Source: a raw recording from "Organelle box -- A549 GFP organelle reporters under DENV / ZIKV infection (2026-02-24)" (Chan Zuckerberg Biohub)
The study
Live A549 human lung adenocarcinoma cells, each well carrying one GFP-tagged organelle marker, were imaged every 6 h on a spinning-disk confocal in two uninfected wells, one dengue-infected well and one Zika-infected well. The collection allows organelles and cell form to be compared across these conditions.

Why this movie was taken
It is one of 8 fields from the dengue well C1 with the MAP4 marker; fields of one well may overlap and are not independent replicates. Left: GFP-MAP4, marking microtubules, as a maximum projection that may not span the whole cell depth, shown reduced in size with gamma 0.7 and fixed contrast; the brightest parts can saturate. Right: label-free phase of the same field, one plane, reconstructed from brightfield. Scale 0.352 µm per pixel. Four frames, at 0, 6, 12 and 18 h after the first; filming began a few hours after virus was added, exact delay and dose not given. No channel reports which cells are infected. Cells can move, divide or detach unseen between frames. Bleaching, drift and focus are uncorrected.

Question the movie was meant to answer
How, if at all, do the microtubule marker and the cells' shape, number and arrangement change over 18 h in a dengue-exposed well, and does this differ from uninfected or Zika-exposed wells?

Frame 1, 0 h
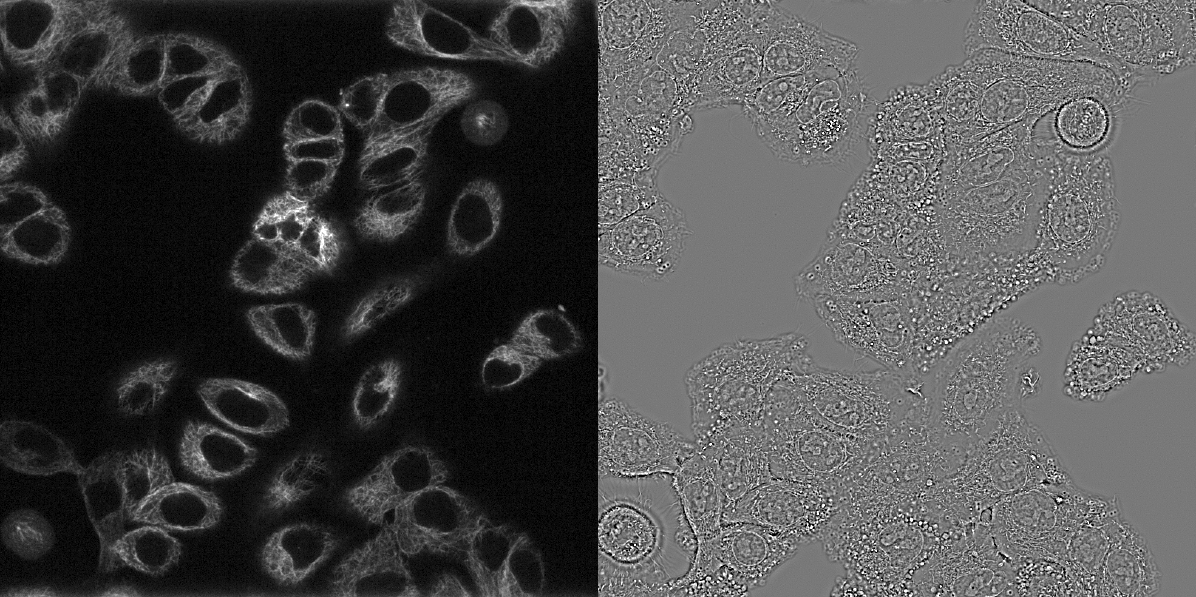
These A549 cells, a lung epithelial cancer line, use microtubules as tracks for dynein and kinesin, to position the nucleus and organelles, and to build the mitotic spindle. MAP4 binds along the microtubule lattice and stabilizes it, so GFP-MAP4 reports the polymer network. Dengue virus replicates on remodelled ER membranes, usually near the nucleus, and in other work its entry and traffic have been linked to microtubules. The experiment asks whether infection disturbs this network, cell shape or cell number.

A few hours after exposure, the cells look largely intact. They lie spread in epithelial islands with open substrate between them, and interphase cells hold fine filament meshworks, often curving around a dark nucleus that excludes MAP4. Phase shows cytoplasm extending beyond the filaments, so thin margins probably lie outside the sampled depth. Two rounded cells, one with clear retraction fibres, carry concentrated MAP4 near their centres, consistent with mitotic spindles, so the population is probably still cycling. One unusually MAP4-rich cell is pierced by several dark compartments, perhaps multiple or lobed nuclei, or vacuoles; varied reporter expression could explain its brightness. Nothing here identifies infected cells, and this early state is the field's own baseline, not an uninfected control.

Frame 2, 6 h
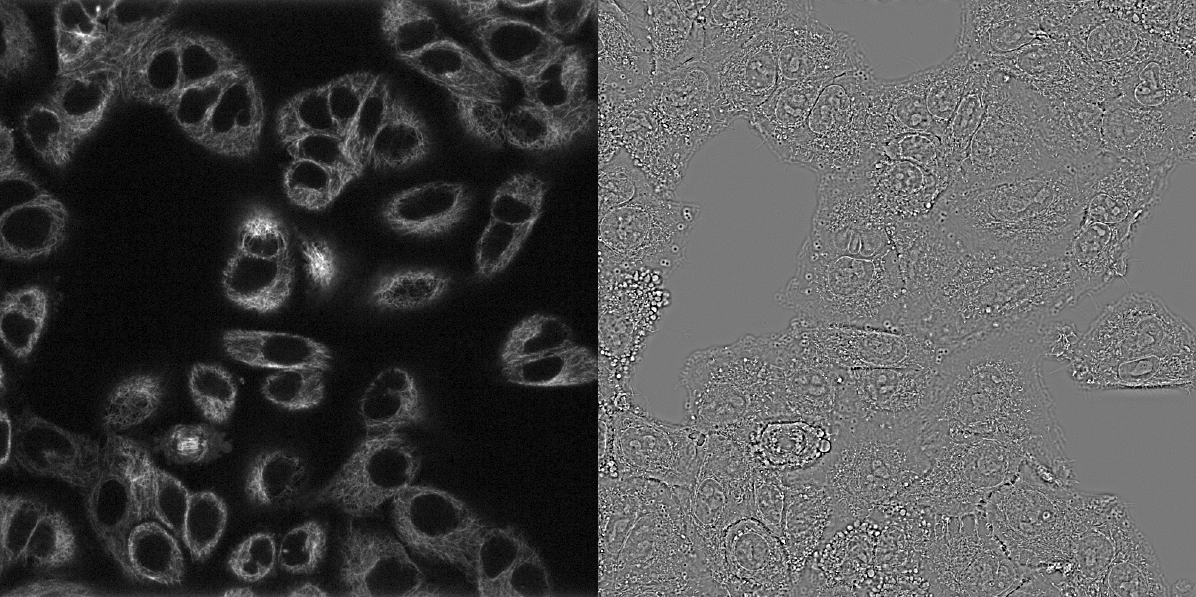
The population keeps cycling and spreading, with no general loss of its microtubules. Both rounded cells are gone, and at each site flat, adjacent cells now hold interphase meshworks. They probably divided and respread, since A549 mitosis takes well under 6 h, but detachment and migration cannot be excluded. Another compact, refractile cell, in the lower island, is in mitosis, probably anaphase: MAP4 marks a barrel of parallel fibres at its centre, with a darker band at each end where chromosomes would sit and curved, aster-like fibres beyond. Blebs swell at one end of the long axis, as cells relax their polar cortex in anaphase in other work (PMC8065111).

Neighbours have rearranged within the islands, and the isolated pair has broadened into a fan with a smooth edge, suggesting active adhesion and migration; open substrate has fallen from about 24% to 14% of the field. The MAP4-rich cell's site now holds a bright cap over a nucleus and a separate dense tuft; division, movement or changed depth could explain this. A vesicle-laden cell at the left-hand island margin still has MAP4 filaments around its nucleus, so its granularity does not show microtubule collapse. None of this can be assigned to dengue.

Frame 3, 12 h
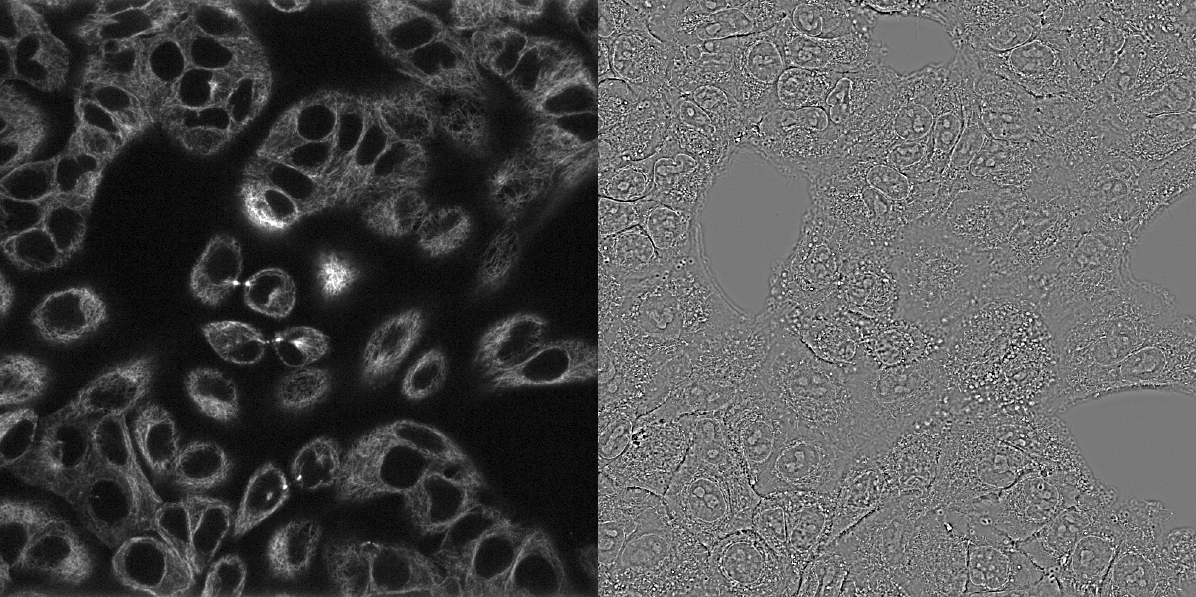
Cell division is now directly visible. Three pairs, two in the central group and one in the lower island, are joined by thin intercellular bridges, with bright MAP4 on both sides of a small dark gap. This fits late cytokinesis: bundled microtubules remain where the spindle midzone was compressed, and dense midbody material probably excludes MAP4 from the middle. The daughters already have meshworks around dark nuclei, and one shows a radiating focus, probably at its centrosome. Abscission is not visibly complete. The compact cell from 6 h is gone and flat cells occupy its site, supporting mitosis.

Division and spreading are closing the sheet: in phase, the large gaps have shrunk and the isolated fan is now joined to its neighbours. The vesicle-laden cell at the left margin is no longer recognizable, whether moved, lost or recovered. A newly granular area right of centre still holds MAP4 filaments. Dengue exposure has not stopped division here, but these dividing cells may be uninfected.

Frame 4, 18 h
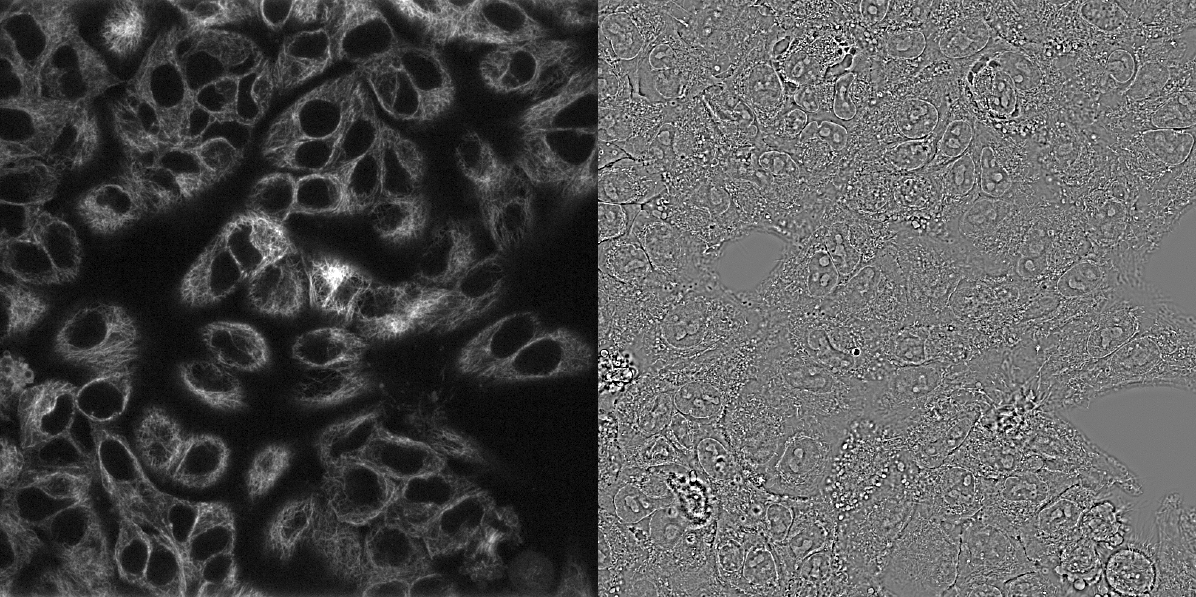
Division continues to the end of the movie. The three intercellular bridges are gone, and flat cells with interphase meshworks occupy their sites, so those daughters have probably completed abscission and respread. At the lower right, where flat interphase cells lay at 12 h, two rounded, blebbing bodies now flank a dense bar of MAP4. This is probably a pair in telophase or early cytokinesis, with the bar as its spindle midzone; a blebbing pair in an uninfected well has the same arrangement. The smooth round cell beside it, about 18 µm across and fringed by retraction fibres, is probably also mitotic: its MAP4 is faint and diffuse, so no spindle is resolved and a detaching cell remains possible.

Spreading and crowding have nearly sealed the sheet: in phase, the upper gap has filled, the left-hand gap is small, and open substrate, mainly at the right, is about 3 to 4% of the field. The MAP4-rich tuft now has filaments around dark compartments beside another bright cell, so it was probably part of an intact cell incompletely sampled in depth.

A few other bodies are probably dying cells or debris. One at the left margin is blebbed, with diffuse MAP4 and round voids; one in the lower-left island is shrunken and shows no MAP4 filaments of its own; one right of centre trails strands with only faint MAP4 fragments, near where granular cells lay at 12 h. Dengue damage, ordinary turnover or crowding could explain them. Most neighbours keep intact networks, with no general microtubule collapse.

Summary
A549 cells use microtubules as transport tracks during interphase and rebuild them into a spindle to divide; GFP-MAP4 reports the polymer. At 0 h, spread islands held meshworks around their nuclei, and two rounded cells had central MAP4 consistent with spindles. By 6 h flat cells occupied those sites, and another cell held a barrel-shaped spindle, probably in anaphase. At 12 h three daughter pairs were joined by bridges with MAP4 on both sides of a dark gap. By 18 h the bridges were gone and interphase cells filled their sites, so abscission probably finished, while at the lower right a blebbing pair flanking a MAP4-dense bar was probably in telophase beside a round, probably mitotic cell. Division was therefore visible or strongly suggested at every time point. Spreading and division together probably closed the sheet: open substrate fell from about 24% to 14%, 7% and 3 to 4% of the field. Most cells kept filamentous networks. At 18 h a few refractile bodies, probably dying cells or debris, lay at the left margin, in the lower-left island and right of centre, with MAP4 diffuse, fragmentary or not detected.

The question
Partly. Within this field, all four frames show interphase meshworks persisting without general collapse or fading. Cells flatten and join into a nearly continuous sheet, and their number rises: nuclei outlined by MAP4 go from roughly 45 to roughly 80 by an approximate tally, from division plus any immigration. Two uninfected, two Zika and one other dengue field behave broadly alike. Meshworks persist and open substrate falls everywhere (about 40% to 9% in both uninfected fields, 28% to 13% and 17% to 4% with Zika, 21% to 2% in the other dengue field). Bridges appear in an uninfected field too, and refractile, blebbed bodies are not confined to dengue. So nothing here is clearly a dengue effect. These are single fields with different starting densities, from one or two wells per condition, so modest differences in growth or death could be missed. In other work tubulin gathered around the nucleus in Zika-infected Huh7 liver cells at 24 h, though another study it cites saw no such change in U2OS cells (PMC10766649). A similar shift in a few infected cells could be missed here, because infection is unlabelled and depth sampling, focus and bleaching are uncorrected.

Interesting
1. Three daughter pairs share late cytokinesis at 12 h. This could be chance, partial synchrony, or slow abscission, perhaps from extra MAP4 or infection. In HeLa cells bridge microtubules are cut about 90 min after furrowing on average (PMC10908825), so the three may have divided close together. An uninfected field also holds two bridged pairs at 6 h, so dengue is not needed to explain them. Imaging every few minutes in all wells, with untagged cells and a midbody marker, would measure bridge lifetime.

2. The left-hand gap shrinks to a small, rounded hole, and the fan-shaped pair keeps a smooth, inward-curving edge from 12 to 18 h. Actin cables may tension these margins while cells crawl or crowd inward. The shapes are clear, the mechanism speculative; live actin and myosin imaging with laser cuts could test it.

3. The MAP4-rich cell at 0 h contains several dark compartments. In the upper-left island, phase shows nuclei with nucleoli in similar compartments, so those are probably tightly packed or multinucleate cells; the MAP4-rich cell could instead hold lobed nuclei or vacuoles. Clusters like these also occur in uninfected fields, which argues against a dengue-specific cause. Confidence is low; DNA and membrane labels in full-depth stacks, with dengue antigen, would distinguish the options.

